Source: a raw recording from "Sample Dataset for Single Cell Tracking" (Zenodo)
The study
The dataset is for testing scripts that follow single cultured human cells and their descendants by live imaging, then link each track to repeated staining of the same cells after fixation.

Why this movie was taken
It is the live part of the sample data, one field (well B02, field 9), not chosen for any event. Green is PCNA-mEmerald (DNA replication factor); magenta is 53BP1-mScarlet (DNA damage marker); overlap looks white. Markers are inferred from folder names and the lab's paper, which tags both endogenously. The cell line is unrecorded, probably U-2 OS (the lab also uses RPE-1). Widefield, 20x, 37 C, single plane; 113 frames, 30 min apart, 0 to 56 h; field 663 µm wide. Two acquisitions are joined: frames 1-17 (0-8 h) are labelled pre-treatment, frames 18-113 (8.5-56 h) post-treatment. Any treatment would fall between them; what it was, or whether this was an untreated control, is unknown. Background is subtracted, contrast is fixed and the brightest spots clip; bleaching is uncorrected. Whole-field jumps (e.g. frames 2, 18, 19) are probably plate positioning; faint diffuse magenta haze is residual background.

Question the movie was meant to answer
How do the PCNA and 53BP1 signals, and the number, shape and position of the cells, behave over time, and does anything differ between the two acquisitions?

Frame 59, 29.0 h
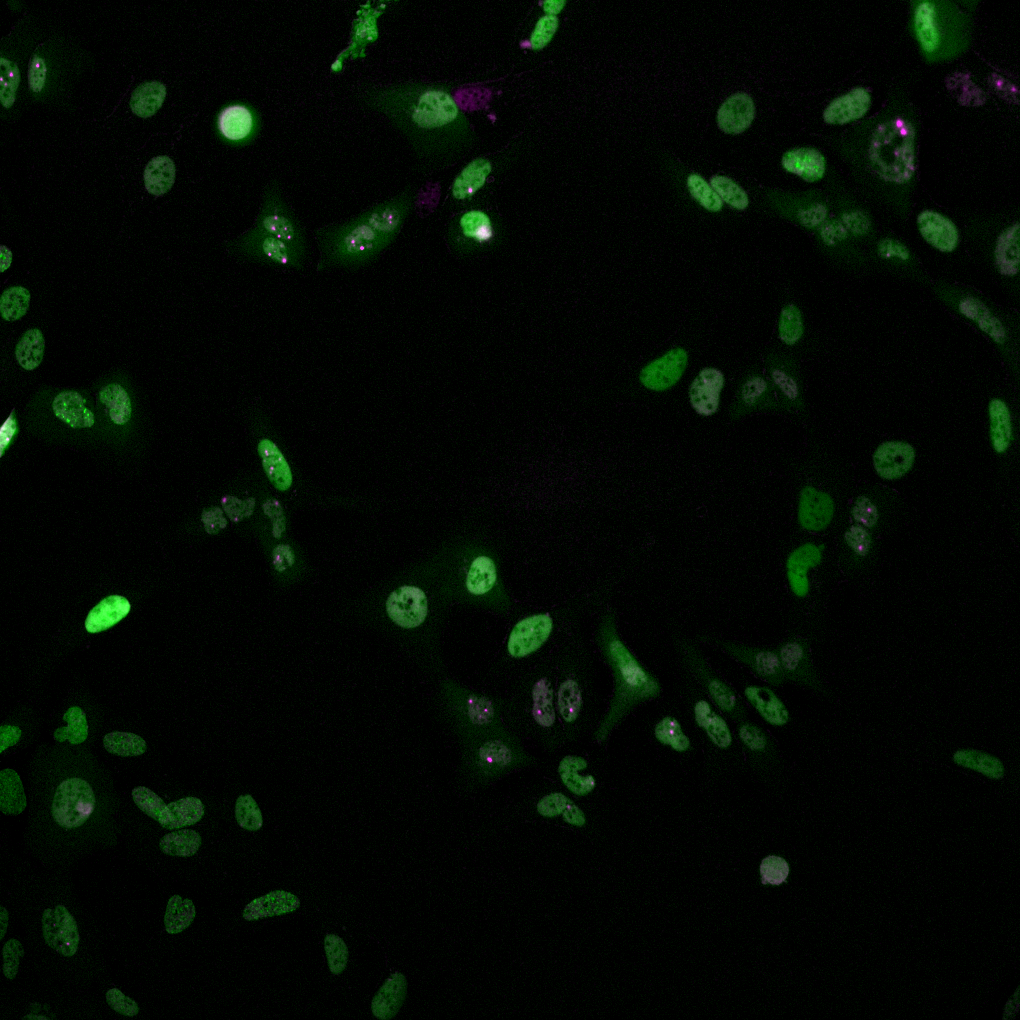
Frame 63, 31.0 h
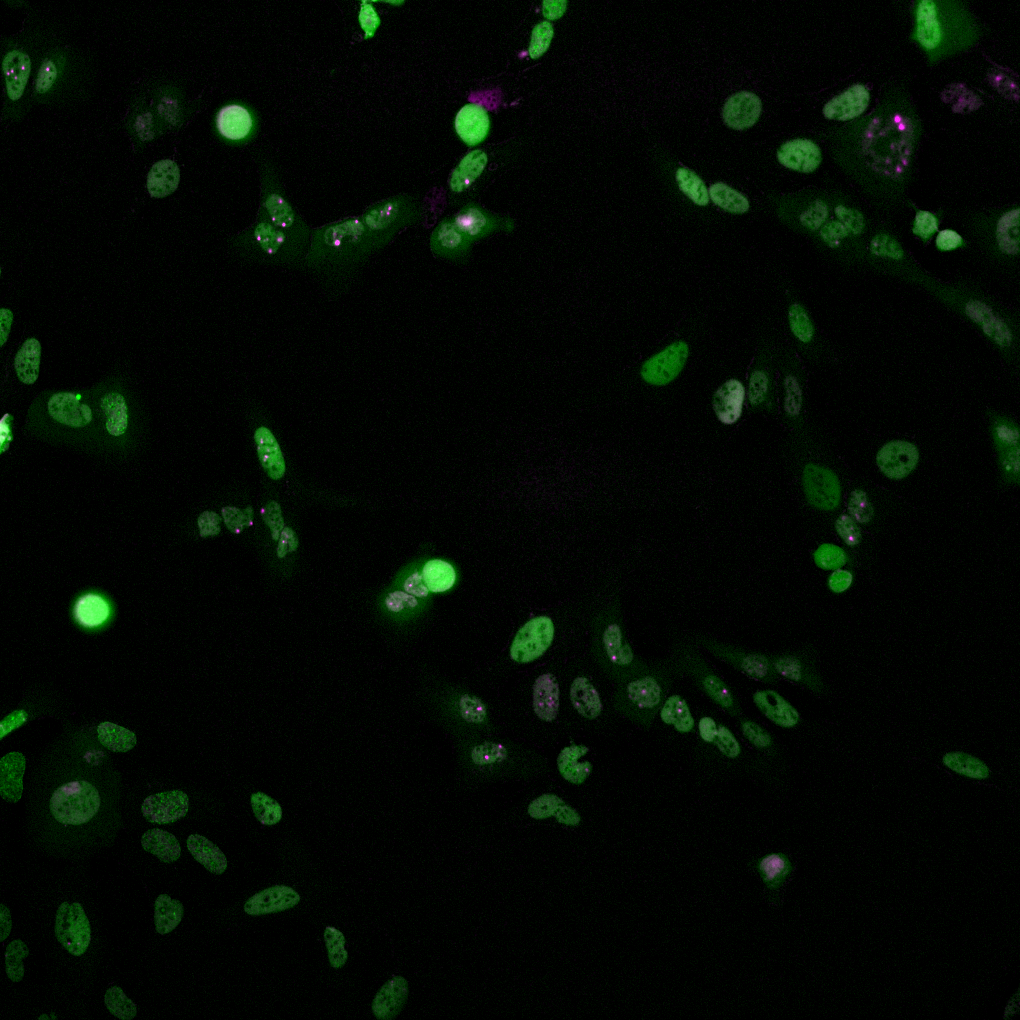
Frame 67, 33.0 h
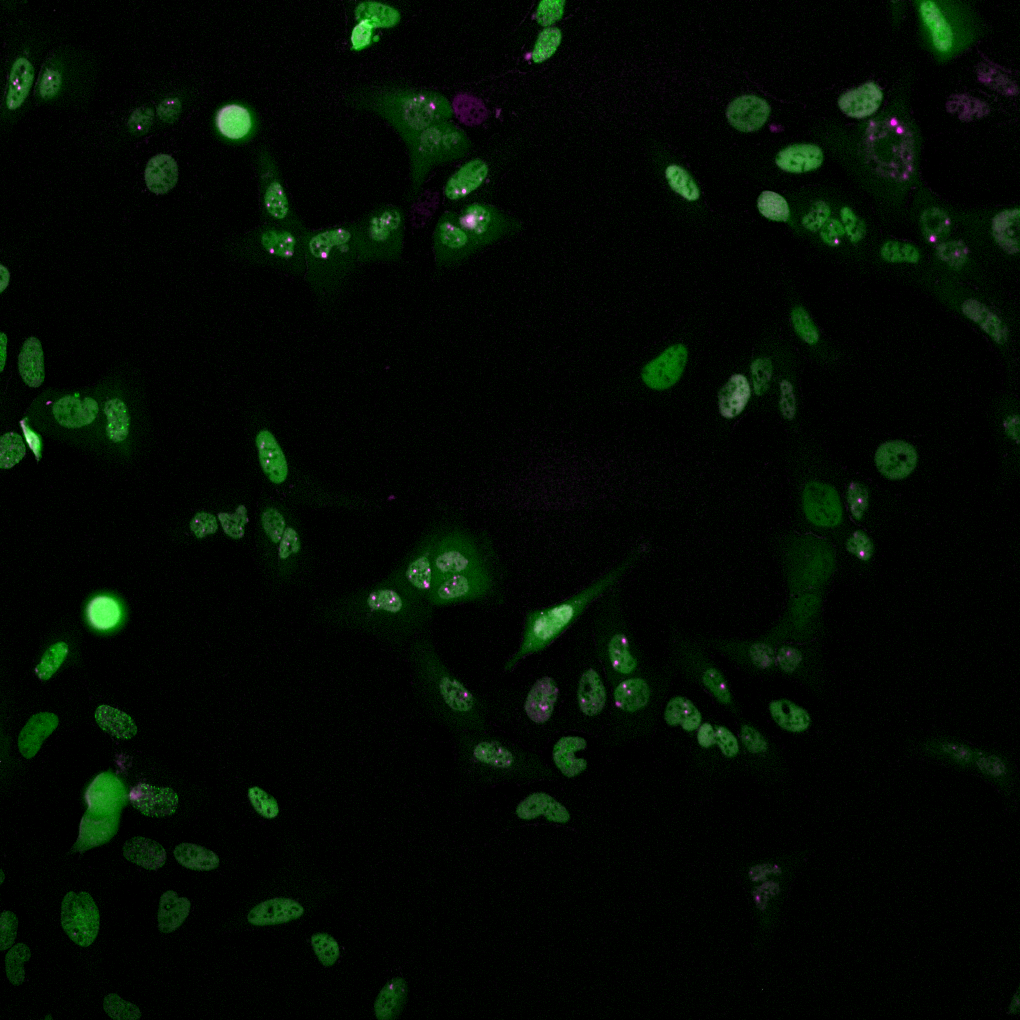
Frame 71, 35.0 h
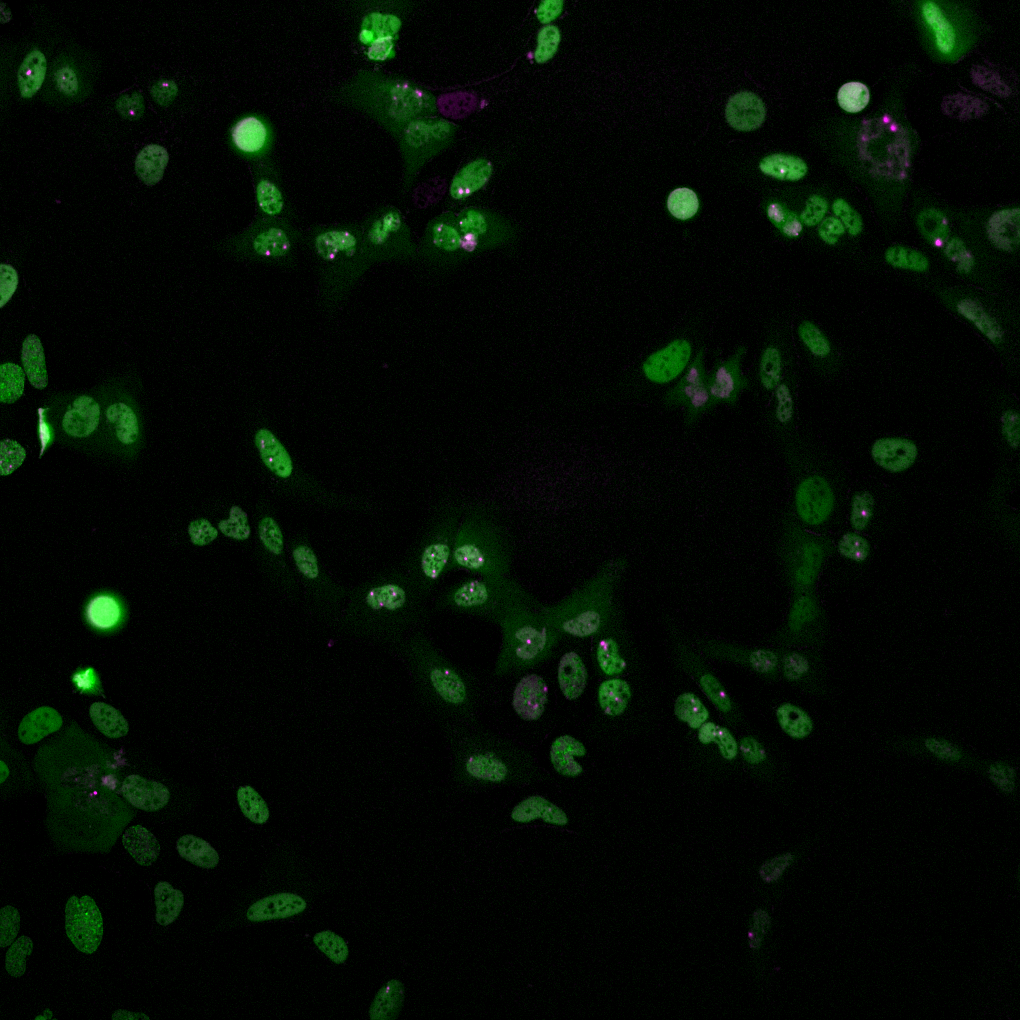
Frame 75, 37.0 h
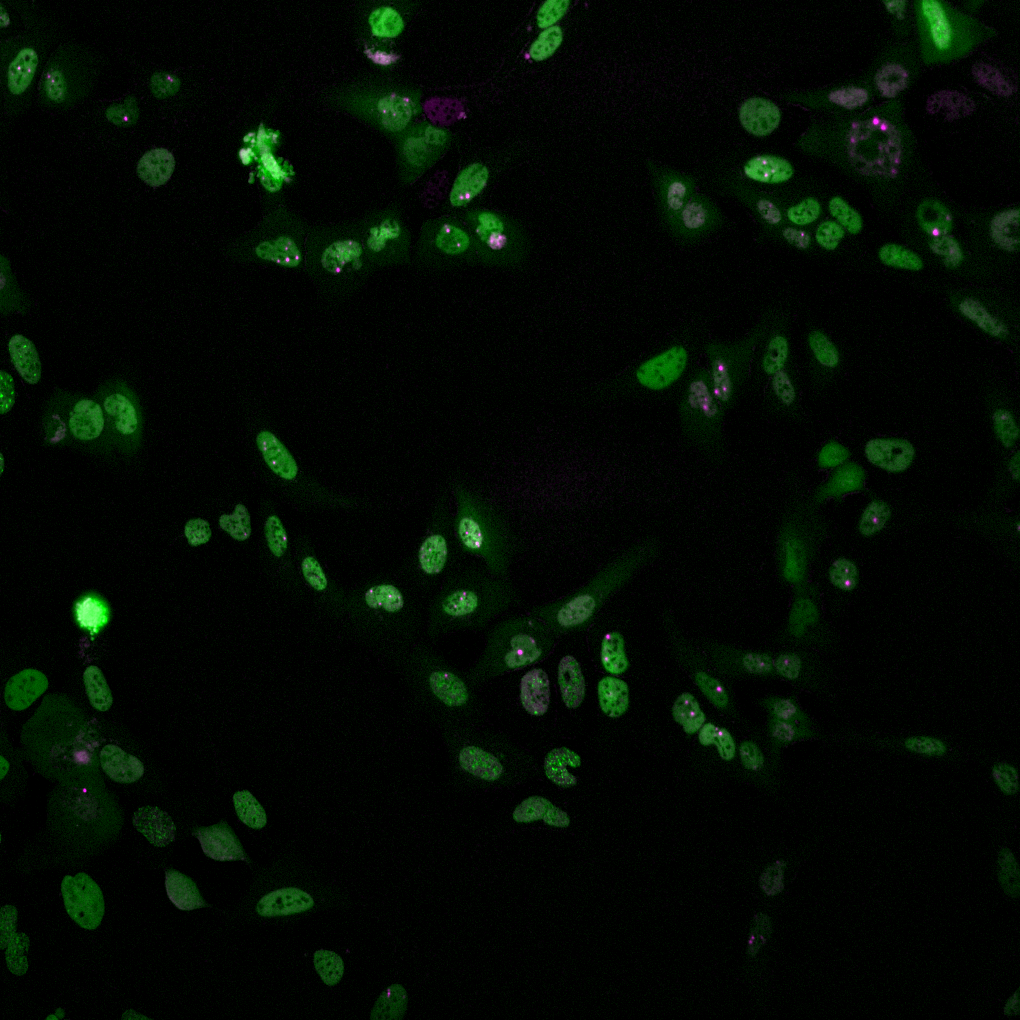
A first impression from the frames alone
A slow mitosis is followed by two daughters that keep 53BP1 foci and do not cycle again. Seen: the nucleus is in interphase at 27 h, the cell is round from 28-28.5 h to 30 h with a local 53BP1 patch, and two small nuclei are seen from 31.5 h, moving apart by 35 h. Both stay small, PCNA-poor and marked by 53BP1 foci to 56 h without visible S phase or division. Rounding of roughly 2 h exceeds the approximately 1 h typical here. Established: in other human cells prolonged mitosis can trigger a 53BP1-USP28-p53 arrest in daughters. Inference: this could be that memory, or arrest from DNA damage or missegregation, or the effect of isolation.

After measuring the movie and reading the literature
Slow division, then two non-replicating daughters with damage foci
One cell took 2 to 2.5 hours to divide instead of the usual half to one hour, and its two daughters kept a DNA-damage marker spot and showed no DNA copying while they could be watched (about 25 hours for one, 20 for the other); daughters of several quick divisions in the same field did the same, so the slow division cannot be singled out as the cause.

What cannot be tested comes first: there is no second movie, no p53, p21 or USP28 readout, and no known treatment. The mechanism is therefore open.

What is seen: one cell in the sparse lower-right corner rounds between 28.0 and 28.5 h, stays spherical for four frames and furrows at 30.5 h, a mitosis of about 2 to 2.5 h. Most rounded cells here last one or two frames. Both daughters (2 of 2) keep 53BP1 foci: the lower has a bright one from 31.5 h, the upper faint ones and then a bright one from about 39 h. Neither shows PCNA replication foci. When eight replicating cells were dimmed to the same brightness, S phase was still detected in all eight. The lower daughter is blurred for its last 5 h.

Three details of the first reading fail. The patch in the round mother exists in one frame in which the channels do not align. Low PCNA does not mark exit in the upper daughter, whose level equals its cycling mother's. The daughters are not born unusually small; the upper rather fails to grow.

Does slowness explain the fate? The evidence points both ways. Daughters of at least four fast mitoses (#23, #26, #55, one of #50/51) also go 21-38 h without S phase, usually with foci. Others with foci start S 21-25 h after birth, so permanent arrest is not shown; and #10's daughters carry foci and cycle promptly. Yet 0 of 4 slow mitoses gave an S-phase daughter, against 20 of 24 scorable fast ones (exact p about 0.003; about 0.014 if unreadable ones count as none; about 0.04 one-sided if ambiguous specks in #14 are S phase). This score is visual, unblinded and post hoc, with edge losses.

The literature offers both ordinary answers. A 53BP1 focus inherited from mother-cell damage goes with a longer G1 in RPE-1 (PMC5364389). Slow mitosis can trigger 53BP1-USP28-p53 arrest, with nuclear foci (PMC4946878). U2OS, the probable line, is reported not to arrest after long mitosis (PMC12316910). The source paper describes inherited 53BP1 lesions; no mitotic-duration analysis was found in the passages searched.

Best reading (inferred, about 55%): inherited or mitotic damage causing long G1 or quiescence, with slow mitosis as a companion sign. This is a known kind of event. The lead worth a test is blinded scoring of mitotic duration against S-phase entry in more fields.

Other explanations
1. Mitotic stopwatch (53BP1-USP28-p53), about 20%. For: slow 0/4 against fast 20/24 mitoses with an S-phase daughter (exact p about 0.003, calculated from the counts); with all four unreadable fast ones counted as none, 20/28 (p about 0.014). If the ambiguous PCNA specks in #14 near f64-70 are S phase, it is 1/4 (one-sided p about 0.04). Moving borderline #54 to slow makes it 0/5 against 20/23. #33 shows foci are not required. Against: post hoc, visual, unblinded, four slow mitoses, two at image edges with a daughter lost; at least four fast mitoses also give non-replicating daughters; probable line U-2 OS is reported not to arrest when mitosis exceeds 60 min or is delayed 4 h (PMC12316910). If RPE-1, this rival is stronger.
2. Missegregation that both slows mitosis and damages daughters, about 15% as sole cause. For: lobed nuclei f64-69, early focus. Against: no bridge or micronucleus resolved; lobed nuclei also occur after a fast mitosis whose daughters cycle (#36).
3. Isolation, about 5%. Only moderately isolated (5th-neighbour distance at the 78th-85th percentile); peripheral #52 daughters replicate and one divides.
4. Missed S phase, about 3%. The dimming test argues against it (8 of 8 detected); defocus of the lower daughter for the last 5 h remains.
5. Unknown treatment after 8 h: not testable here; overlaps the main explanation.

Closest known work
Nearest: PMC5364389 (Barr 2017; passages opened): live mRuby-PCNA and GFP-53BP1 in RPE-1; both sisters have a focus in 34/142 mitoses; focus-bearing G1 is longer; p21-dependent arrest from mother-cell damage. Same readouts and outcome; the passages read do not relate it to mitotic duration.
PMC4946878 (eLife 2016; passages opened): mitosis of about 100 min after centrosome loss leads to 53BP1-USP28-p53 arrest; 53BP1, p53 and USP28 form large nuclear foci (in p21-null cells). Same sequence; engineered trigger.
PMC12316910 (2025; passages opened): U2OS do not arrest after long mitosis; against the stopwatch if these are U-2 OS.
PMC12176655 (source; passages opened): inherited 53BP1 lesions and sister heterogeneity in the same kind of reporter cells.
PMC10702821, PMC11466822 (abstracts only): stopwatch mechanism and review.
Left as new: only an unblinded, one-field association of spontaneous slow mitosis with absent S phase.

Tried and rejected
First submission's '21 of 27' was an approximate tally; recounted one by one as 20 of 24 scorable. S-phase daughter seen: #10, 17, 18, 25, 31, 32, 35, 36, 37, 38, 39, 40, 43, 44, 45, 47, 50/51, 52, 53, 56. None in any readable daughter: #23, 26, 54, 55. Unreadable: #30, 34, 41, 57. #60 excluded (19.5 h, none). The a check and 35 Fisher values used older counts and are replaced. First round-cell detector useless (1099 hits). Automatic daughter tracks swapped in crowds (#30.1, #49.1, #31.1, #45.1 are wrong or duplicate), so only some were rechecked in fixed windows; #31, #35, #37 and #40 rest partly on tracked strips. Segmentation splits the dim lower daughter. Low PCNA as a sign of exit rejected for the upper daughter. The patch in the round mother rejected as evidence of damage. Not run because impossible here: staining for p53, p21, Ki-67; USP28 loss; blinded scoring; other fields.
Image processing: background subtraction, fixed contrast and magenta smoothing cannot create a 2 h rounding or persistent foci; 30 min sampling limits durations to +/-0.5 h; single plane and defocus could hide foci; clipping affects bright foci amplitudes; field jumps occur at f2, f18 and f19 only, outside this event though #14 rounds across f17-19.

